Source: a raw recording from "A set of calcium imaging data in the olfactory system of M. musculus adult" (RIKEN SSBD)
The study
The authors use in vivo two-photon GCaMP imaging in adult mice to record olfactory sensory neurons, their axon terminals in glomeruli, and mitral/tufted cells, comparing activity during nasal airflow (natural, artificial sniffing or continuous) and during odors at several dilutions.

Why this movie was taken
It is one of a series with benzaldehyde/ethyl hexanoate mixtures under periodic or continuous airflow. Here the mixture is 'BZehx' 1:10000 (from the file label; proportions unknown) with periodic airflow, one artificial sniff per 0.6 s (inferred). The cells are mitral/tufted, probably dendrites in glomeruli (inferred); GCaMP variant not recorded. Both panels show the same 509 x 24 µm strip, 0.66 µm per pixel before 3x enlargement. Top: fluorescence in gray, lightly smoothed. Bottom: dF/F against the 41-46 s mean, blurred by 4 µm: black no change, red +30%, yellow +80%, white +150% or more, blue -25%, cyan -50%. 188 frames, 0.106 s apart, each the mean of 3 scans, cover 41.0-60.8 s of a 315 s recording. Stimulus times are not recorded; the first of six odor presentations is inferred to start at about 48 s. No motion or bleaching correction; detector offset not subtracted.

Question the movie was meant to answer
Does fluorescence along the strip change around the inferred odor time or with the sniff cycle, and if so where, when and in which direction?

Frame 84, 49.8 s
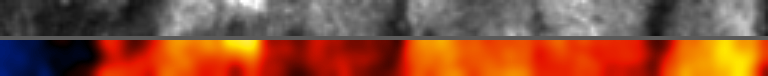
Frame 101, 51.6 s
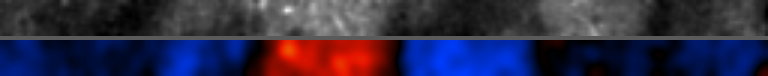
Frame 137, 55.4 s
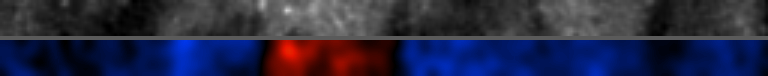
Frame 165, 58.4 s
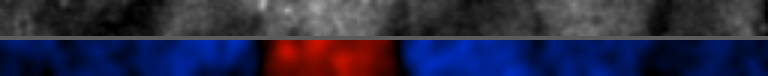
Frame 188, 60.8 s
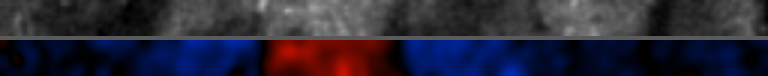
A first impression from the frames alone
The middle nearly resets after the odor bursts, then enters a sniff-paced excited state that shows no clear decay for about 10 s. Seen: after two odor-driven bursts, calcium returns to within a few percent of baseline at 50.0-50.1 s. It then pulses about every 0.6 s from about 50.9 s to the end. The kymograph shows about 17 pulses with no clear decline in peak size, on a small raised floor. Before odor this patch had little rhythm after its first cycles. Known: slow GCaMP decay would fall steadily from the burst, not restart after a gap. Inference: odor may switch this glomerulus's mitral/tufted cells into a state in which each airflow pulse drives them strongly. Possible causes are late or lingering sensory input, raised output-cell excitability, or disinhibition. The notes report that the mean is also raised under continuous airflow with the same mixture label, but without strong pulses, so the lasting state and its pacing may be separate processes. There is one trial per condition, and movement in depth is not measured.

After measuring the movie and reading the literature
After the odor, one glomerulus pulses with airflow
In one recording, after a brief smell, one patch of a mouse's smell center stayed brighter and flashed late in each puff of nasal air for at least ten seconds while neighbors dimmed, but leftover odor has not been ruled out as the cause.

Limits first. The full pattern is in 1 of 4 movies, one glomerulus, one odor presentation. The tests that would settle its cause (airway odor, sensory-terminal imaging, repeats, blanks) cannot be run on these files.

Within that limit the observation holds. Two odor bursts (+139%, +100%) fall to +6% at 50.12 s. After a weak shelf, 17 pulses follow to the end, 0.603 s apart, with no decline. The reset is about one weak cycle, only slightly below later troughs. The raised mean is large, 36%, and level across both 5 s halves. The sniff rhythm goes from 21% to over 80% of the signal's variance.

Artefact is unlikely. The rise covers one glomerulus, lateral motion is negligible, and the far-left rhythm is unchanged. Scan averaging cannot create a rhythm in one patch. Local depth movement was not measured.

Two things were missed. The pulses come later in the sniff than the odor bursts, 17 of 17 by half-rise time, about 0.28 s by peak. Neighbors also shift, by 0.12-0.16 s, so only about half is special to this glomerulus. And the strong responder to the right is suppressed by a third with halved pulses.

The other movies separate two parts. The raised mean occurs in 2 of 2 movies with this mixture label and 0 of 2 with the other. Rhythm needs periodic air: movie 29, with continuous air, has a raised mean that declines and no rhythm. In movie 32 a weak late rhythm exists before odor. Release from the suppressed neighbor fails, since movie 32 has nearly the same suppression without the state.

Cause is untested. Lingering odor (about 50%) explains mixture dependence, pacing and late timing; higher concentration shortened latency for a strong ligand in PMC5890244, and poor clearance is a known problem (PMC6597857). A circuit after-effect (about 35%) better fits the lack of decay and the weak first cycle. A partly different dendritic pattern after odor is seen in 2 of 4 movies, but it is modest and rests on two spots picked after looking; movie 31 shows no difference in the masked pattern.

The source paper was not found and the record is silent. The nearest opened paper, PMC13066794, already reports long, odor-specific, inverted post-odor activity in mouse glomeruli. What remains as new is the sniff pacing and late phase of the after-activity in one glomerulus that odor also excited. The earlier afterimage paper could not be opened and may cover some of this. It is a lead worth six more presentations, not a result.

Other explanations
1. Circuit after-effect (post-odor excitation or altered gain in output cells): about 35%, untested. For: no decay; a weak cycle first; neighbors suppressed; a weak late rhythm already exists before odor in movie 32 that odor could amplify. Against: no input recording, no repeats.
2. Release from the suppressed right neighbor alone: under 5%. In movie 32, B is suppressed almost as much (-0.264 vs -0.335, first 5 s) yet the middle rises 1%. In movie 30, B recovers while the middle stays level (r 0.10).
3. Long-lasting sensory neuron firing: about 8%, untested. Could follow mixture identity; pacing by airflow unexplained.
4. Slow GCaMP decay: excluded as sole cause. Signal falls to +0.06 and rises again 17 times without decline.
5. Motion, focus, bleaching, display: under 3%. Registration stable; left rhythm unchanged; one glomerulus only. Depth not measured.
6. Spontaneous fluctuation: under 5%. The split by mixture label is 2/2 against 0/2, but n is tiny.

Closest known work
Nearest opened: PMC13066794. Mouse mitral/tufted glomerular dendrites, GCaMP6f, 5 s odors; odor-specific OFF patterns, anticorrelated with ON patterns, persist for tens of seconds. Same: long odor-specific post-odor activity in glomerular output, ON responders inverted. Left as new in the passages read: pacing and phase of the after-activity within the sniff, and excitation of the same glomerulus both during and after odor.
Patterson et al. 2013, PNAS, 'odor afterimage': not in the open collection, not read; cited in checks. It may already cover breath-paced after-activity.
PMC6597857 (opened): artificial inhalation, two-photon; inhalation-paced responses, some clean-air responses, brief post-odor transients ascribed to poor clearance. No 10 s non-decaying train in the passages read.
PMC5890244 (opened): sister cells of one glomerulus differ; latency shortens with concentration for a strong ligand. First sniff after odor onset only.
PMC3578271 (abstract only): juxtaglomerular neurons coding odor offset.

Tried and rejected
My first version said the 288/318 spot contrast rises in all four movies; a check narrows that to two. It also gave the whole 0.28 s phase shift to the middle; neighbors share about half. Motion and duplicates: negative.
Could projection, averaging or excerpting have made it? The strip is one plane, with no z projection described. Averaging 3 scans gives 5.7 frames per cycle; it blunts pulses and limits timing to roughly 0.1 s per event but cannot place a rhythm in one glomerulus. Unsubtracted offset affects percentages, not raw amplitudes or phase. Excerpting matters most: one of six presentations, ending at 60.8 s, so duration, recovery and repeatability are unknown.
Carry-over between files: middle/C brightness ratio 0.85-0.89 in all four, so no evidence. Reset as a general feature: rejected, as in continuous movie 29 the middle is still well above baseline at 50.0-50.2 s, with bursts peaking somewhat later.

